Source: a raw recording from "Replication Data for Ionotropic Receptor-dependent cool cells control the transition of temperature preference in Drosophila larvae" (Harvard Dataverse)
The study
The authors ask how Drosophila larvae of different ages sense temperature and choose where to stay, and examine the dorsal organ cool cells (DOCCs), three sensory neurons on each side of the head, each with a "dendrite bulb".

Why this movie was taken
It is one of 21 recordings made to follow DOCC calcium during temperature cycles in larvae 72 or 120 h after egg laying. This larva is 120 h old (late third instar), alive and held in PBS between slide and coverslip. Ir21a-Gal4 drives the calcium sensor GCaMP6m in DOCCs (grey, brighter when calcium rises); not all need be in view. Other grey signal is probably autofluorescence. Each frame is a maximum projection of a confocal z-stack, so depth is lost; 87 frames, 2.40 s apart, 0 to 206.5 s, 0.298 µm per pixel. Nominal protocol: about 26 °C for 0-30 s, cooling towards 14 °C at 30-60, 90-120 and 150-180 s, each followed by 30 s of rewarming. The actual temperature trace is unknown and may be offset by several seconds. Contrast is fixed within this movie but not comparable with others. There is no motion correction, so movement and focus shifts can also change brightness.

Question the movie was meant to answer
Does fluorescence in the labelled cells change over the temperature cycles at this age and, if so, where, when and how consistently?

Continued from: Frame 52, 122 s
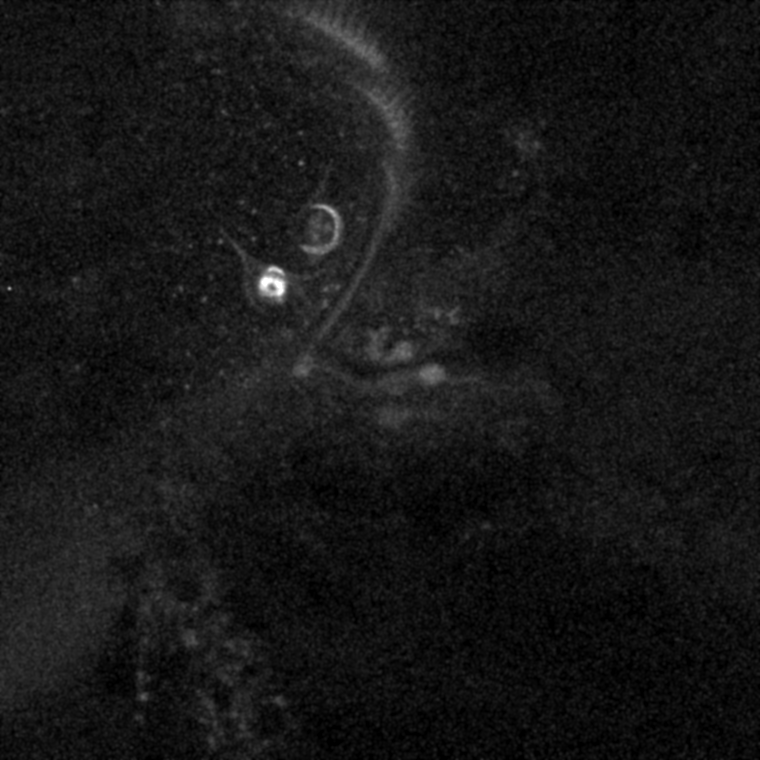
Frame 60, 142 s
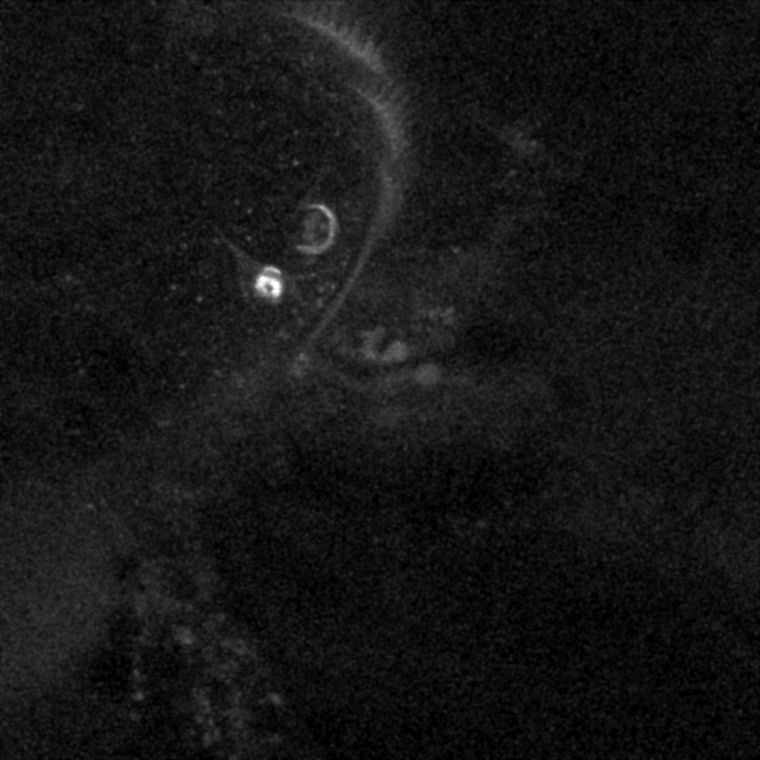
The cool cells are probably clearing their second calcium load, as rewarming reduces the Ir21a-dependent drive and removal overtakes entry. The clearest soma stays bright to about 125 s, then fades gradually, is about halfway down by 133 s, and by 142 s is clearly dimmer. Its dendrite turns from a traceable line into a diffuse band, and the lower cell sinks almost into the background. The likely dendrite bulb also fades while the spot beside it stays level.

The capped ring and crescent end nearly as bright as at 122 s, so this meets the test set then and repeats the decline after the first cooling. They do dim slowly after about 134 s, and the head drifts slightly sideways, so some focus loss may contribute late, but the soma and bulb lose much more. GCaMP6m normally follows falling calcium within a second or so; the slower fade therefore probably reflects gradual rewarming or slow calcium clearance. The thickening on the dendrite path fades in step, a second fall in the likely third soma, though from a much smaller peak than after the first cooling.

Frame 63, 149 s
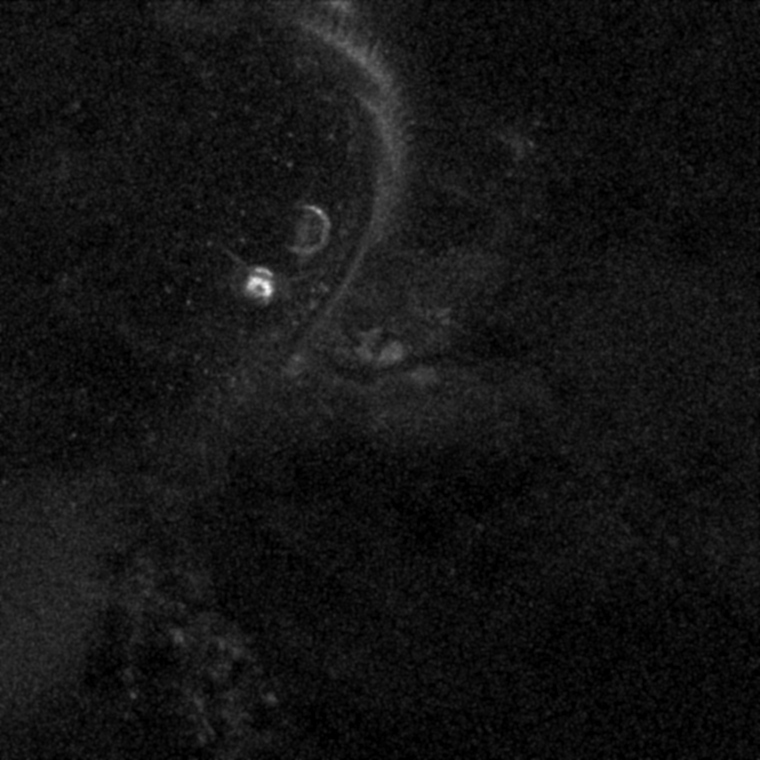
The clearest cool cell probably approaches its resting calcium as nominal rewarming ends, with removal still outpacing the weakened Ir21a-dependent entry. Its soma fades step by step from 142 to 149 s, from a distinct rounded body to a faint patch near its level before the first cooling, and the remaining band of its dendrite becomes hard to follow. The lower cell is no longer distinguishable. Loss of signal along the whole neuron is what a falling cytoplasmic calcium level would produce.

The upper pair, lying right beside this soma, changes much less, so the fade is not a general loss of signal. However, the head drifts slightly sideways and the capped ring and crescent dim steadily throughout, by about a fifth to a quarter, so this last stretch includes some focus loss. The likely dendrite bulb and the spot beside it blur into one soft patch, too indistinct to tell falling calcium from defocus. Two cooling periods have now each been followed by a slow decline; the third rise should start from this low level.

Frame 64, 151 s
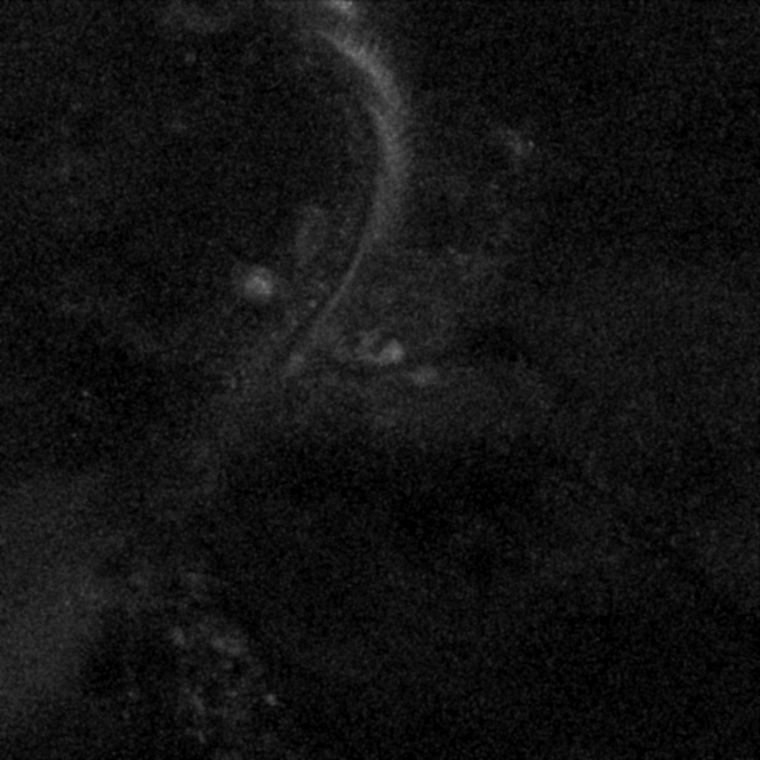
The cool cells have probably not yet begun a visible third calcium rise, because the only large change at nominal cooling onset is another jump of the head through focus. Between 149 and 151 s the capped ring loses most of its brightness and fine structure, and the crescent collapses into a faint oval. This repeats the losses at 31 and 91 s, about 60 s apart, so displacement linked to the temperature switch is now much likelier than spontaneous larval contraction.

The clearest cool cell's soma remains a faint patch, at most slightly more compact, with no traceable dendrite or axon, and the lower cell is still not distinguishable. The compact body of the upper pair sharpens slightly, as deeper tissue entering focus would. Low calcium fits a neuron that has just finished rewarming: Ir21a-dependent entry probably needs several seconds of falling temperature to outpace removal, as the delay of about 10 s in the second cycle suggests. Brightening from this new depth would be the third response.

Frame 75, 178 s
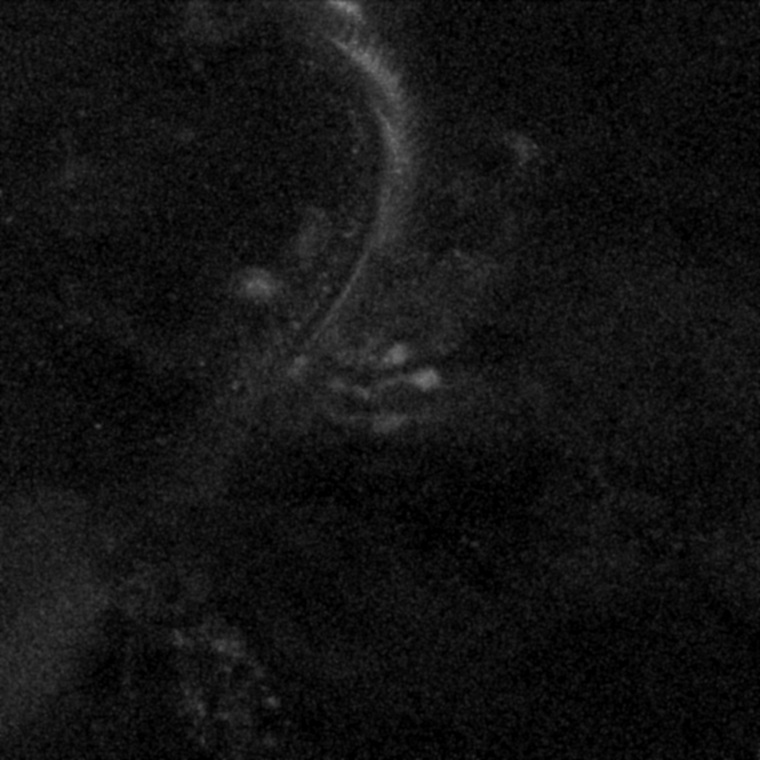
The cool cells probably raise their calcium a third time, as falling temperature again lets Ir21a-dependent and voltage-gated entry outpace removal. The clearest soma is still faint at 158 s, starts to rise at about 161-164 s, reaches most of its height by 168-173 s and then stays high. Its dendrite emerges as a wavy line toward the fold, and the lower bipolar cell reappears by about 168 s. Three rises after three nominal cooling onsets make a repeatable response likely in at least these two neurons. The rise starts more than 10 s after the abrupt jump at 151 s, so it is separate from it, although the capped ring dims and partly recovers as focus adjusts. Onset is now about as late as, or slightly later than, in the second cooling.

The upper pair's compact body sharpens by 156 s and then stays nearly steady, showing no matching rise, even though it seems to taper toward the fold. The likely dendrite bulb brightens modestly while the spot beside it stays level, so calcium probably rises there again, but where it rises first remains unresolved.

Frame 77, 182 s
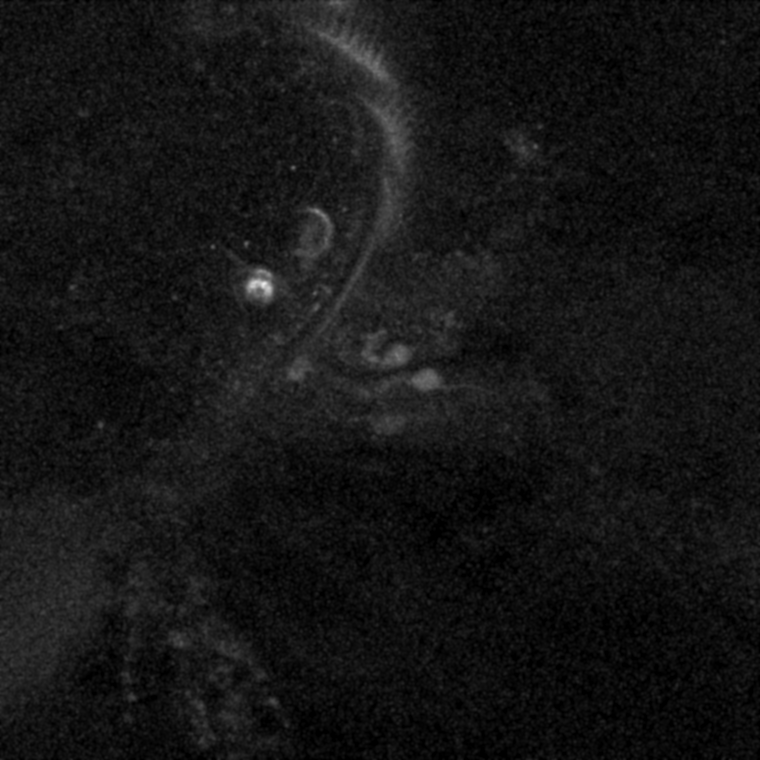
The clearest cool cell probably still holds most of its third calcium load, because the head jumps through focus just after nominal rewarming begins and hides any early fall. The capped ring sharpens slightly by 180 s, then brightens abruptly by 182 s as the crescent and nearby fine cuticular lines reappear. Six jumps, one near every nominal switch, make thermal displacement by far the likeliest cause.

The clearest soma stays bright but softens, and its probable axon can now be followed farther away from the fold, while its wavy dendrite blurs. One process gaining while the other fades suggests a tilted neuron crossing the imaged depth, not calcium changing cell-wide. The likely dendrite bulb brightens in the same step as the ring, so most of that gain is focus. The lower cell dims slightly, which lost focus or falling Ir21a drive could explain.

Beside the compact upper body, the hooked profile of the warm start returns where a taper appeared at 178 s, so that taper was probably the same structure out of focus, not a dendrite. The swelling on the dendrite path is only faintly suggested this time.

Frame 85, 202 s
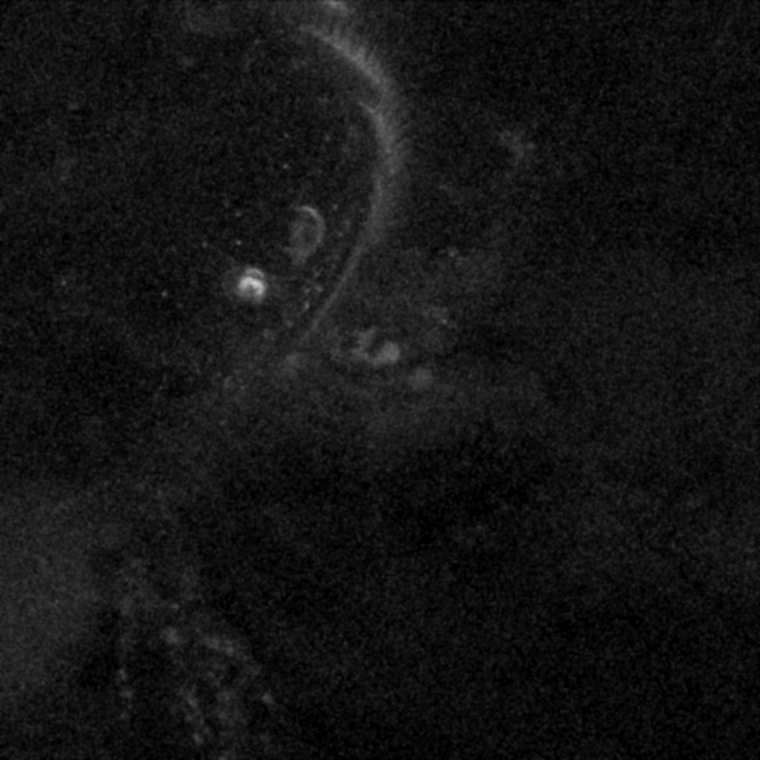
The cool cells probably clear their third calcium load, as rewarming again weakens the Ir21a-dependent drive and removal overtakes entry. The clearest soma stays bright to about 185 s, fades gradually, is halfway down by about 191 s and is only a faint patch by 202 s. Its dendrite is still traceable near 190 s and then dissolves, its probable axon disappears, and the lower cell sinks into the background by about 194 s. The likely dendrite bulb fades a little later, mostly after 192 s, while the spot beside it stays nearly level.

Through 194 s the capped ring and crescent stay at least as sharp as at 182 s, although they pass their best focus at 187 s; the soma loses far more than they do, so this stretch passes the steady-cuticle test for a third time. By 199-202 s both soften, so focus loss probably adds to the final dimming of the soma and bulb.

The upper pair, right beside the soma, stays nearly steady with its hooked profile, which argues against a responding neuron there. Three rises, each followed by a slow decline, make a repeatable cooling response likely in two cells, though its true size remains uncertain. The likely third, shallower soma was clear only after the first two coolings.

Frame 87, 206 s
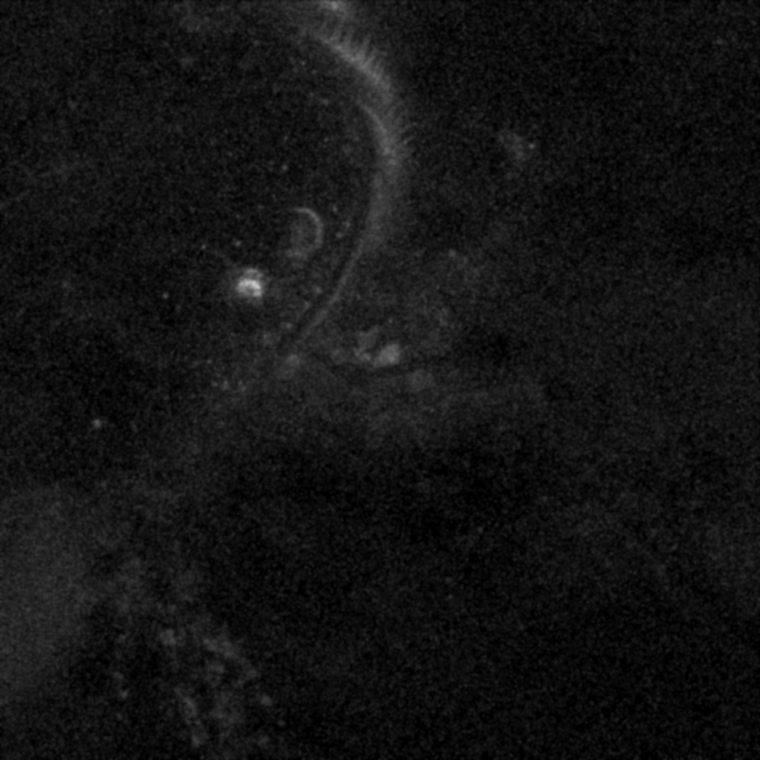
The clearest cool cell is probably back at about its resting calcium as the recording ends, late in the third nominal rewarming, with removal still outpacing the weakened Ir21a-dependent entry. Its soma fades a little more, from a faint compact patch at 202 s to a diffuse trace barely above background at 206 s, with no dendrite or axon traceable and the lower cell still indistinguishable. The compact body of the upper pair stays clear right beside it.

The capped ring and crescent change profile slightly, so drift in focus may add to this small last step. No abrupt jump occurs, as expected between temperature switches.

Across the movie, at least one cool cell, and probably a second, raises calcium during each of three nominal coolings and loses it slowly on rewarming. A third, shallower soma probably did so in the first two cycles, and one likely dendrite bulb rises and falls with the somata beside a steady spot. That supports a repeatable cooling response at 120 h. Focus changes at the switches leave the exact size of the response uncertain and keep the bulb's onset, and any third-cycle response of the third cell, unresolved.

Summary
The dorsal organ cool cells tell the larva that its surroundings are cooling. In other work, receptors containing Ir21a depolarise these neurons as temperature falls, and their calcium rises (PMC4851551). Here GCaMP6m shows little cool-cell signal during the warm start (0-29 s). During the first nominal cooling, one bipolar neuron brightens from about 34 s to nearly three times its warm level and stays bright to 60 s; a second, dimmer bipolar cell appears below it. As rewarming begins, a third rounded body, probably a shallower cool cell, stands out on the dendrite path. All three fade to near their warm level by 89 s. The clearest soma then rises at about 101-103 s and fades by 149 s, and rises again at about 164-169 s and fades by 202-206 s. Probably, cooling-gated and voltage-gated entry outpaces calcium removal during cooling, and removal wins on rewarming. The head also jumps through focus near all six nominal switches, probably through thermal displacement, so abrupt steps there are not calcium.

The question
The movie answers largely yes. At 120 h, fluorescence probably rises with cooling in one cool cell's soma and processes, and in a second, dimmer cell, in three cycles out of three. A third soma probably responds in the first two. The bright neuron at 58 s, against its faint soma at 91, 151 and 206 s, shows the cycle; 118 and 178 s show the repeats. The strongest evidence is the gradual fading while cuticle stayed fairly sharp (62-84, 125-142 and 185-194 s). One likely dendrite bulb also rises and falls, beside a spot that stays level, though focus jumps add to it in the later cycles. The upper pair shows no response. Focus leaves amplitude uncertain, and no real temperature trace exists. One larva cannot reveal an age difference.

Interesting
1. The clearest soma takes about 20 s or more to fade after each cooling, and the likely dendrite bulb fades about 5 s later. Calcium clearance may be slow, or the larva may rewarm late. I am fairly sure of the slow fade, not its cause. Recording temperature beside the head, with a calcium-insensitive reference fluorophore, would separate these.

2. The rise begins about 4, 11 and 14 s after the three nominal onsets, with lower peaks in the later cycles, then levels off each time before cooling nominally ends. Another 120 h larva of the series shows similar growing delays. Cooling may lag more with each cycle, or the cells may adapt. Confidence in the delays is high, in the cause low. Ramps of different rates and long cold holds, with temperature measured, would distinguish them.

3. The cells differ: the second is dimmer, and the likely third weakens from cycle to cycle. In other work each ganglion has two A-type cool cells and one slower B-type (PMC11459462), but differences in depth could also explain this. Confidence is low. A nuclear red marker driven by Ir21a-Gal4 would identify the cells; comparing Ir21a mutants would test whether the responses depend on the receptor.

